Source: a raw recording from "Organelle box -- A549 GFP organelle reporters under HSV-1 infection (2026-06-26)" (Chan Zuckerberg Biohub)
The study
Live A549 human lung adenocarcinoma cells, each well carrying one GFP-tagged organelle marker, are left uninfected or given mCherry-tagged herpes simplex virus 1 (HSV-1) at MOI 3 and filmed on a spinning-disk confocal. For this marker there are 32 infected fields (wells B5, C5) and 9 uninfected fields (well A5). Fields of one well may overlap and are not independent replicates.

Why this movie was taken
It is one infected field of a systematic collection, not chosen for what it shows. Four panels show the same field. Top left: GFP-tagged G3BP1, a stress granule marker, as a maximum projection that may not span the cells' whole depth. Top right: label-free phase reconstructed from brightfield, one plane. Bottom left: the virus's mCherry, which fills infected cells, one plane. Bottom right: Hoechst (DNA), one plane. There are 7 frames, at 0, 3, 6, 9, 12, 15 and 18 h after virus was added; cells can move, divide or detach unseen between them. Scale 0.352 µm per pixel. Fluorescence has fixed contrast and gamma 0.7; the brightest parts can saturate. Bleaching, drift and focus are not corrected.

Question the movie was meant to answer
Do the G3BP1 signal, cell shape, nuclei and viral mCherry change over 18 h after HSV-1 is added, and if so, when and in which cells?

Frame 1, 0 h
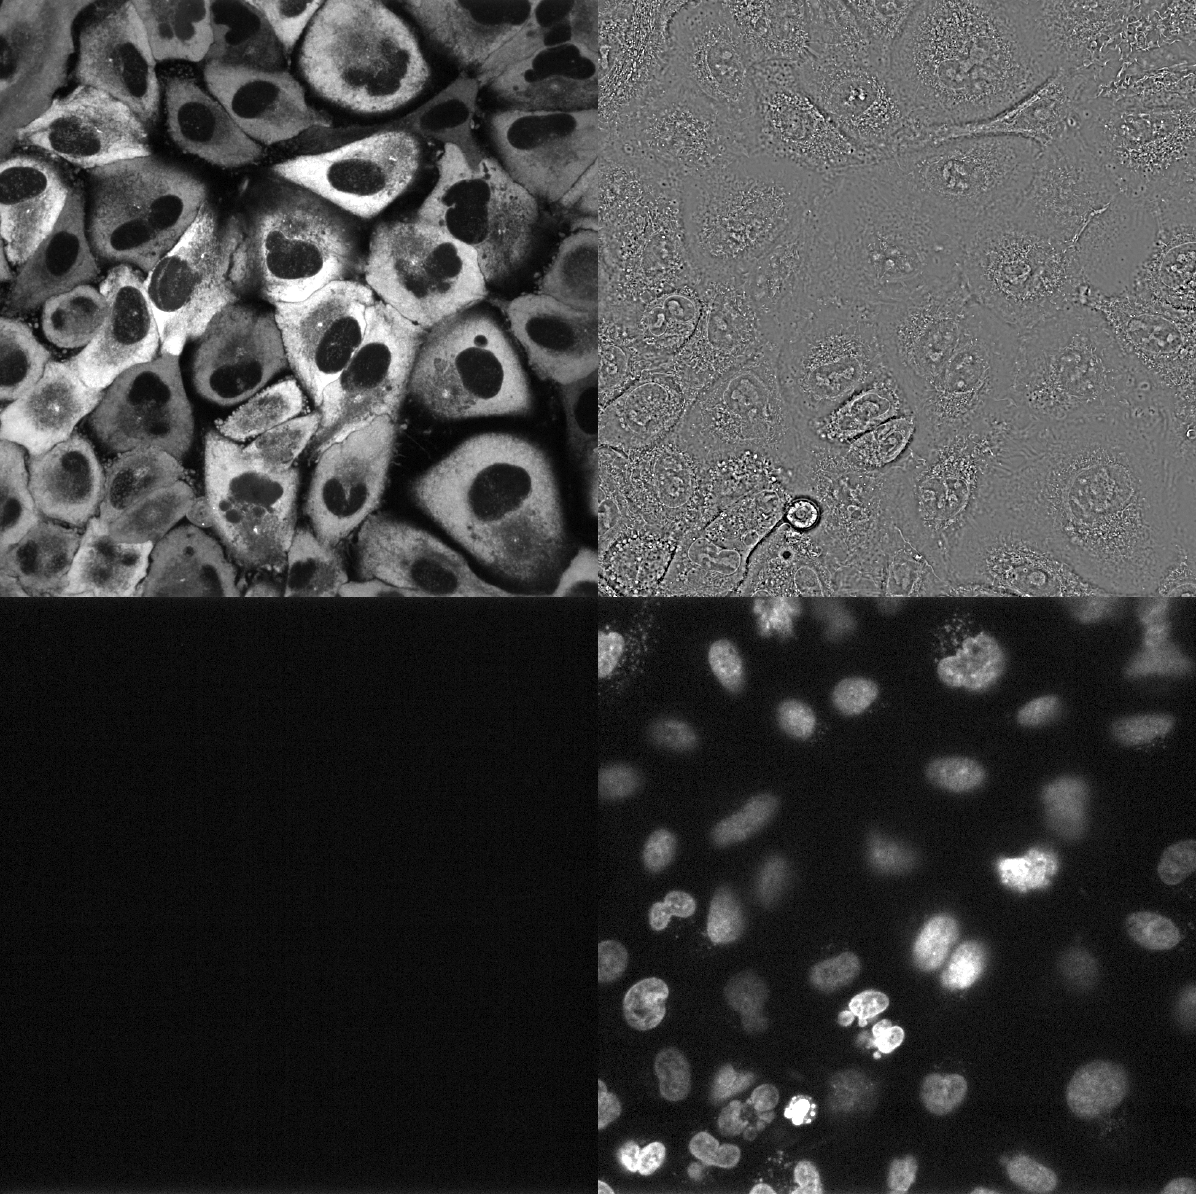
These A549 cells form a nearly confluent epithelial sheet whose translation control can be read through G3BP1, an RNA-binding protein. In unstressed cells G3BP1 stays dispersed in the cytoplasm. When translation initiation stalls, for example after the double-stranded RNA sensor PKR phosphorylates eIF2α, released mRNA drives G3BP1 to condense into stress granules. HSV-1 delivers its genome to the nucleus, where it is transcribed and replicated. In other work, the virus's vhs nuclease, ICP34.5 and Us11 blunt the PKR and stress granule response. The experiment therefore asks whether infected cells ever assemble granules, or whether the virus keeps G3BP1 dispersed.

At 0 h the sheet looks largely unstressed. G3BP1 fills the cytoplasm smoothly and is excluded from nuclei, with only a few tiny bright specks in scattered cells, too sparse to call a stress granule response. Its level differs widely between neighbours, probably reflecting unequal reporter expression. No cell shows viral mCherry, as expected before viral genes are expressed. Most cells are flat, with visible nucleoli, but the population is not pristine: several nuclei are lobed or accompanied by micronucleus-like bodies, and one rounded cell holds compact, fragmented DNA, suggesting apoptosis. These defects precede any detectable infection, so they cannot later be credited to the virus.

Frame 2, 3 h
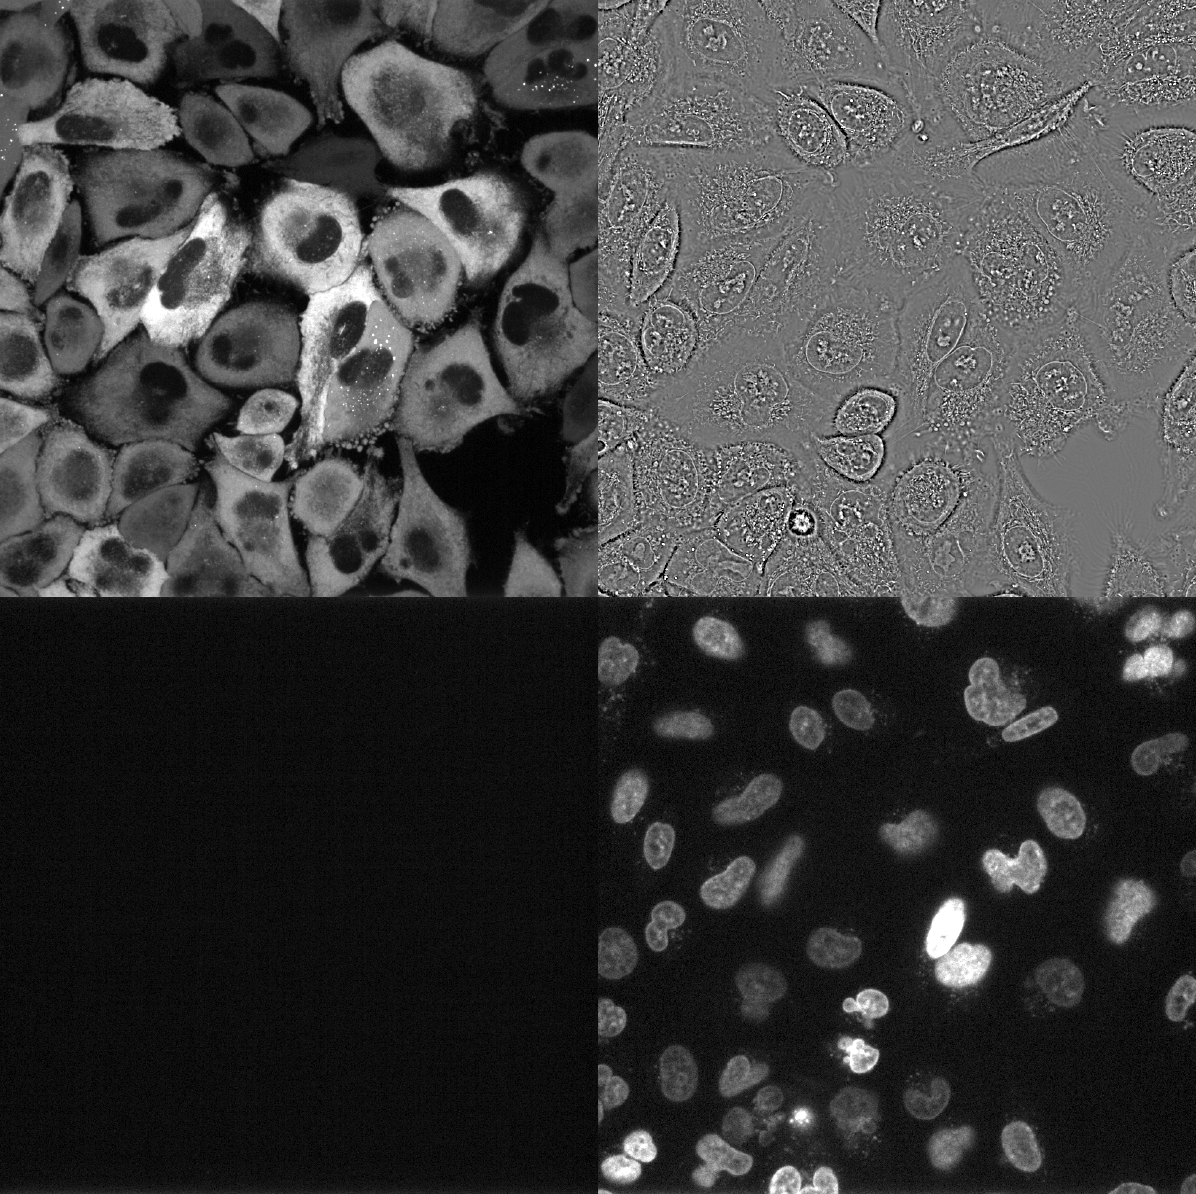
A few cells have begun condensing G3BP1, while most keep it dispersed. Small, round, scattered puncta fill the cytoplasm of one cell of the central adjoining pair, the cell with clustered nuclear lobes at the upper right edge, and a cell at the left edge; the central cell's brighter partner has almost none. The trigger therefore acts cell by cell and does not simply follow reporter level. Translation arrest through PKR and eIF2α is plausible, but such small granules could also be the RNase L-dependent bodies that dsRNA induces in A549 cells in other work [PMC7008361]. No viral mCherry is detectable, so these cells could be in early infection, aborting it, or stressed for other reasons.

Meanwhile the sheet begins to loosen: cells pull in, a cell-free gap opens at lower right, and small blebs line several margins. Uninfected fields, though sparser, do not lose cover over these hours, so early viral effects or inoculation stress are likelier than imaging stress. Many nuclei are more sharply outlined by Hoechst than at 0 h, but none has a clearly dark interior. The single plane may simply cut them more cleanly now, so this is not yet evidence of chromatin margination.

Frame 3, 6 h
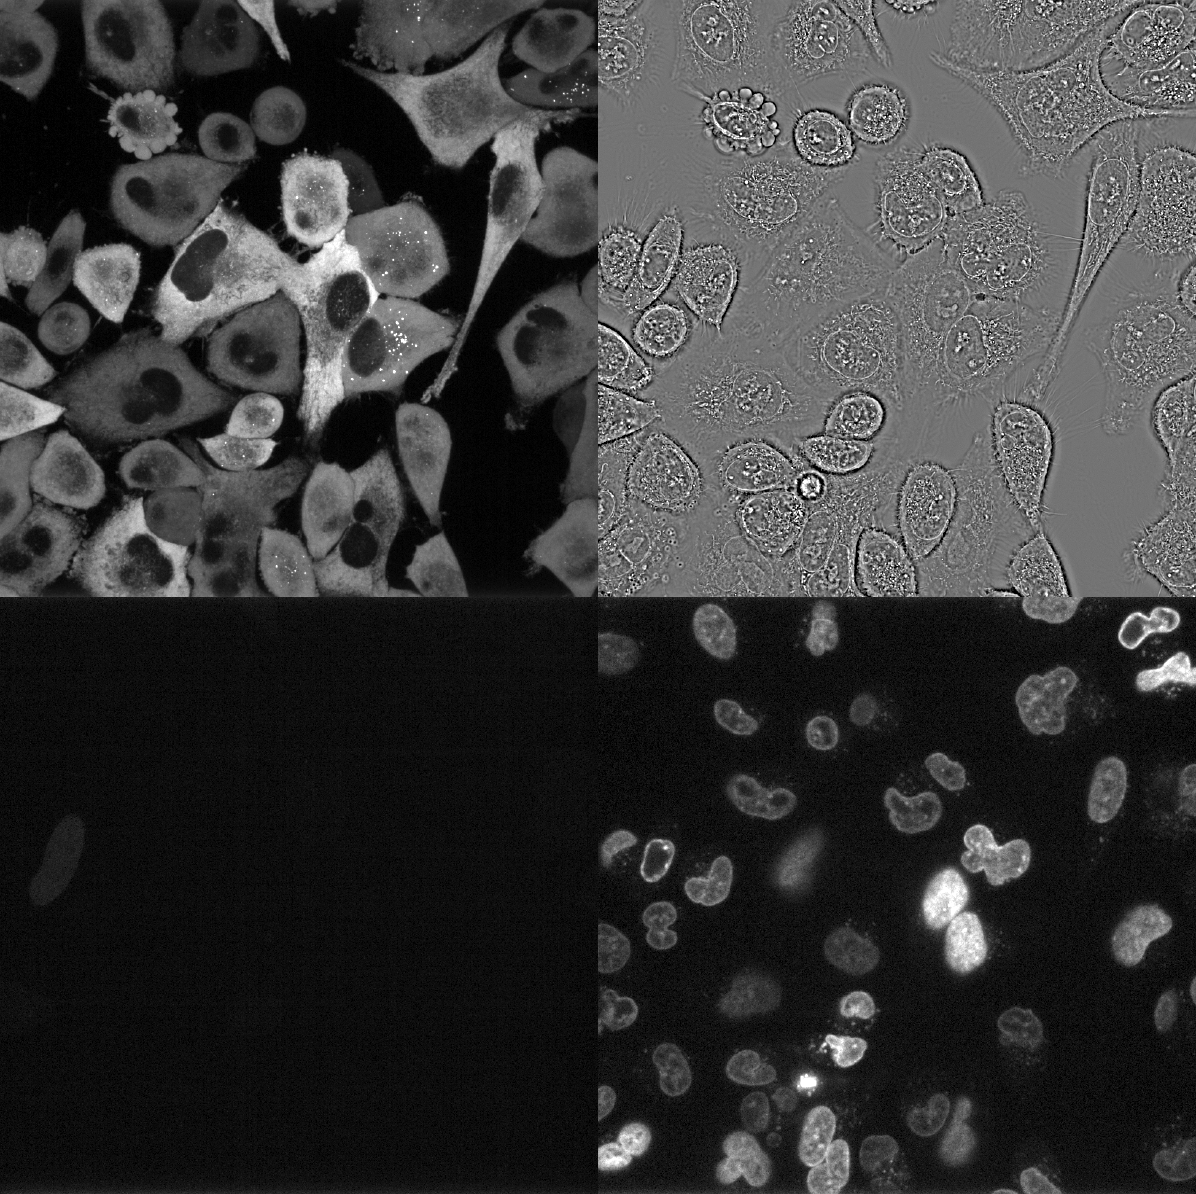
Viral gene expression has become clear in one cell and is just emerging in several others. The thin spindle cell near the left edge carries unmistakable mCherry while its G3BP1 stays smooth. Its nucleus, without a dark centre at 3 h, now shows a Hoechst rim around a dark interior, the chromatin margination that accompanies growth of HSV-1 replication compartments in other work [PMC6832731]. About five more cells rise barely above background, including the rounded bright cell above the central pair, which holds a few fine G3BP1 specks.

Elsewhere G3BP1 condensation spreads. The granule-bearing cell of the central pair now has about 30 larger, brighter puncta where it had about 50 small ones, which suggests fusion or ripening. Its lobed-nucleus neighbour, with only fine specks at 3 h, now has bright puncta too, as do a few others. The most prominent granules are in cells without detectable mCherry. That fits viral suppression of granules but does not establish it, since mCherry-negative cells may already be infected. One granule-free cell at upper right, without clear mCherry, has rim-stained nuclear lobes.

Many cells round up or retract, widening the gaps, and one blebs heavily. Uninfected cells at this time are still spreading to close their gaps, so the retraction is probably a response to the virus or inoculum rather than to imaging.

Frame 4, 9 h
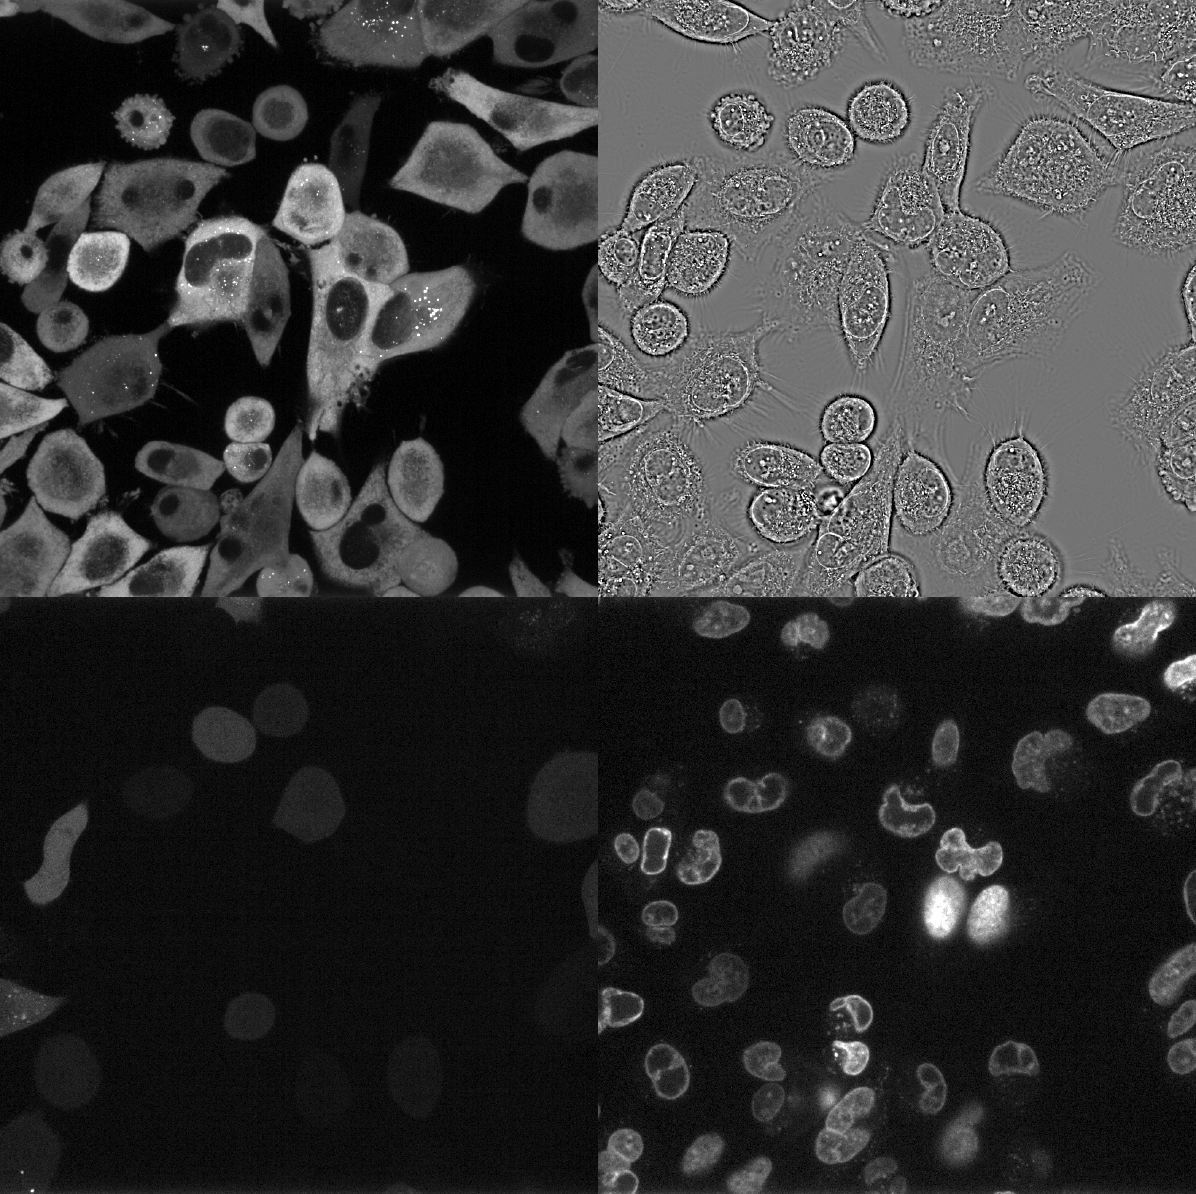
Viral gene expression has spread from one clear cell to about sixteen. The spindle cell near the left edge is much brighter in mCherry, and many newly positive cells are rounded. Several positives have Hoechst-rimmed, dark-centred nuclei, so margination and viral gene expression increasingly occur in the same cells, as expected if replication compartments are displacing host chromatin. In two positives, at the left edge and upper right, mCherry also forms small bright foci.

G3BP1 stays mostly dispersed in positive cells, with at most a few fine specks. Prominent granules occur mainly in mCherry-negative cells: the granule-bearing cell of the central pair has clustered its puncta, now about 20, beside an unmarginated nucleus, and the bright cell with a bean-shaped nucleus to its left has newly formed them. The lobed-nucleus neighbour has lost most of its puncta while rounding and gaining nuclear rims, still without detectable mCherry. Granules can therefore disassemble, possibly as viral proteins suppress PKR signalling, though relief of stress could also explain it.

The sheet keeps opening as cells contract, covering nearly 60% of the field against nearly 90% at the start. Some rounded cells remain mCherry-negative, so rounding alone does not identify infection.

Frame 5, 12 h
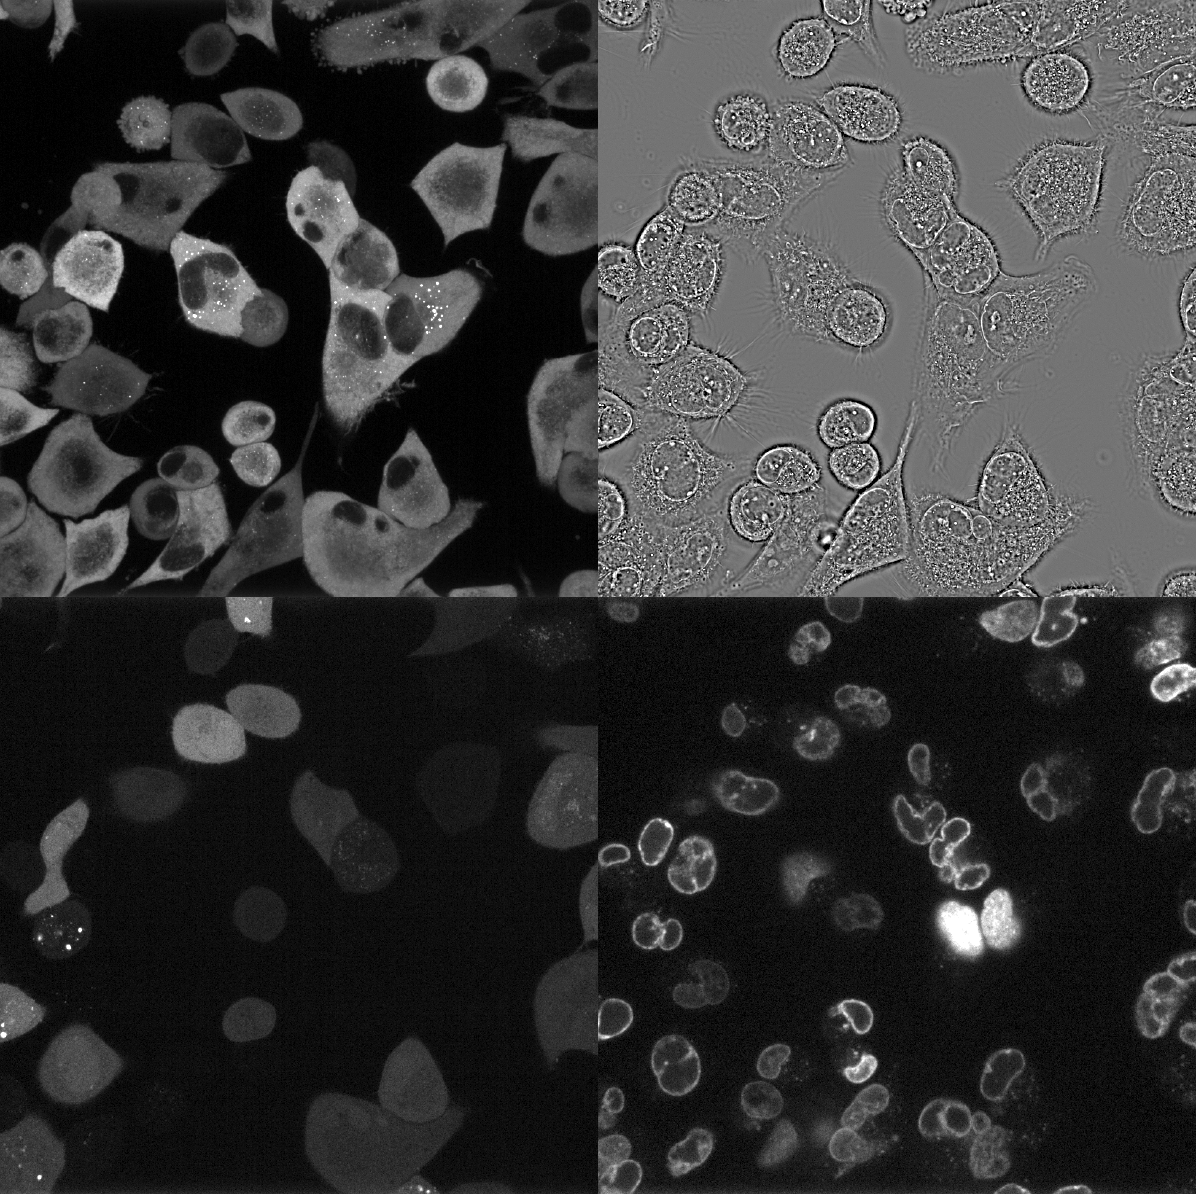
Viral gene expression keeps spreading and deepening: about thirty cells now carry viral mCherry, though some only faintly, and many earlier positives are brighter. The lobed-nucleus neighbour is informative. Its G3BP1 puncta had largely gone by 9 h, and it now shows faint, partly speckled mCherry and strongly rimmed nuclear lobes. Loss of granules before detectable reporter is compatible with early viral control of PKR, but stress could also have eased before the reporter rose.

The slender partner of the bean-nucleus cell has rounded, gained faint mCherry and stayed smooth. The bean-nucleus cell itself remains mCherry-negative without clear margination, and more of its puncta are bright. The granule-bearing cell of the central pair keeps a stable set of large granules rather than making more. The separation is not absolute: the bright positive cell above that pair keeps several fine G3BP1 specks.

In one rounded cell near the left edge, mCherry forms bright foci that G3BP1 does not mirror, so these are not G3BP1 granules. The largest lie within the Hoechst-outlined nuclear lobes, which points to nuclear accumulation of the tagged product, perhaps as aggregates or at viral assembly sites, rather than to lysosomes. Several formerly rounded cells, including some positives, have become angular again, so rounding is partly reversible.

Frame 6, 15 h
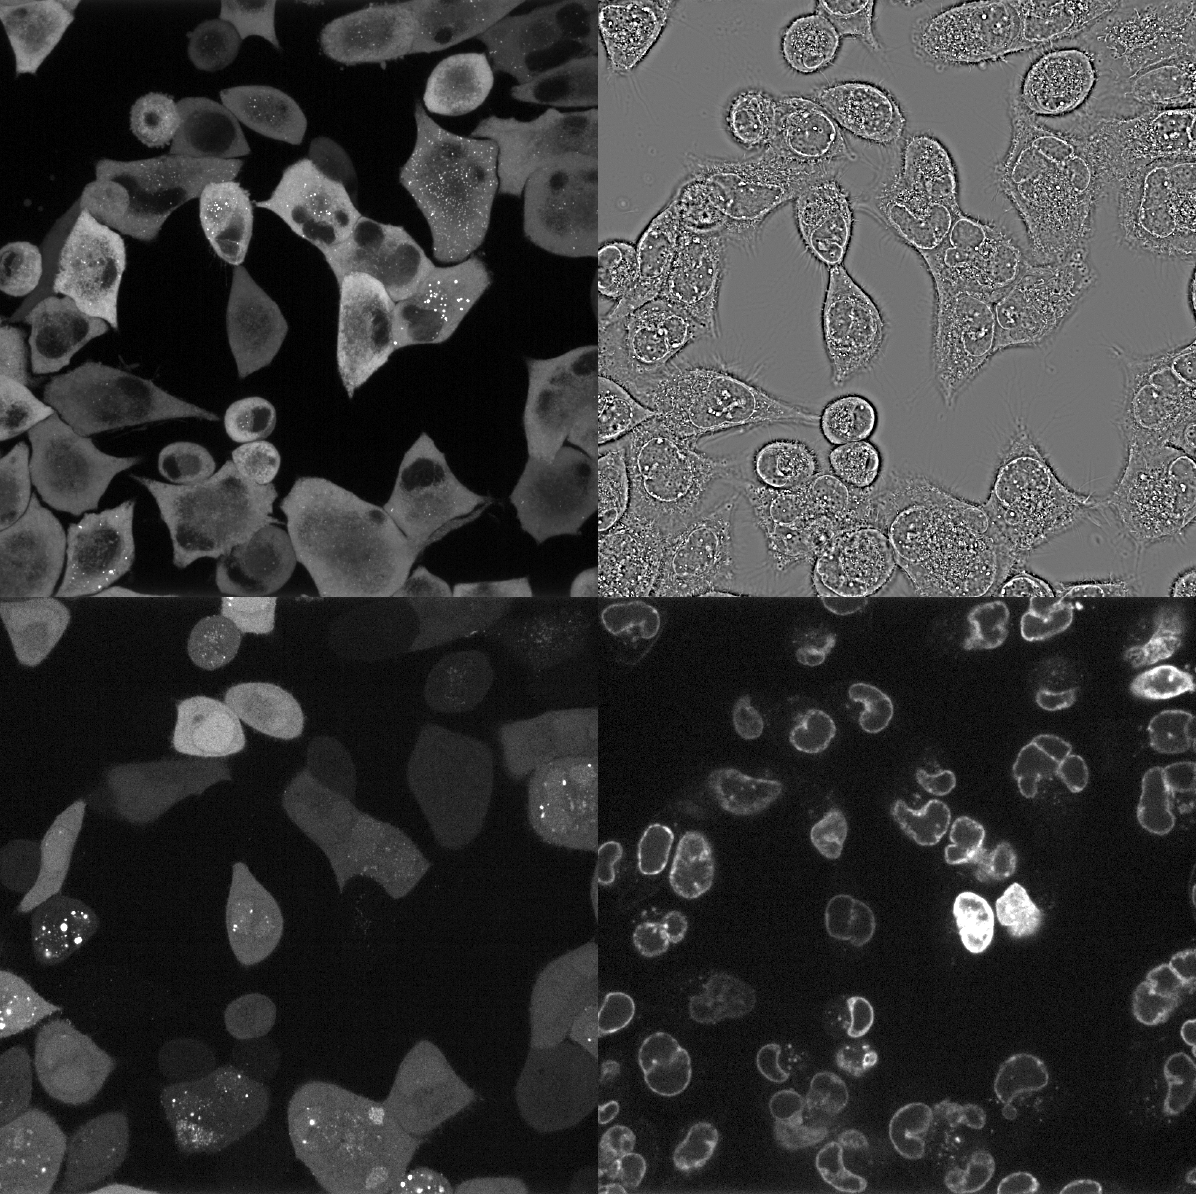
Infection and G3BP1 condensation now clearly overlap, so viral suppression cannot be all-or-none. The angular cell at upper right, smooth and only faintly mCherry-positive at 12 h, now holds many fine G3BP1 puncta, with mCherry still modest and nuclear lobes strongly rimmed. Puncta also appear along the edge of a positive cell at lower left. Complementary HSV-1 transcripts can form dsRNA, which vhs normally limits [PMC6821131], so a response that escapes viral control is plausible; such fine bodies could be RNase L-dependent rather than classical stress granules. The opposite course also occurs: a punctate cell at the upper edge loses its granules as its mCherry rises. Most positives remain largely smooth.

The brighter partner of the central pair is now being infected too. Its intensely stained nucleus is clearing in patches behind a bright rim, and faint mCherry specks appear over that nucleus while its G3BP1 is still nearly smooth. The granule-bearing cell keeps its large granules without detectable mCherry. The bean-nucleus cell, also negative, has shrunk markedly and retains puncta, while its smooth, brighter-mCherry partner has elongated again.

Viral mCherry has reached more cells, and several contain bright foci that G3BP1 does not mirror. In two of these cells most foci lie inside the nucleus, consistent with nuclear aggregates or assembly sites.

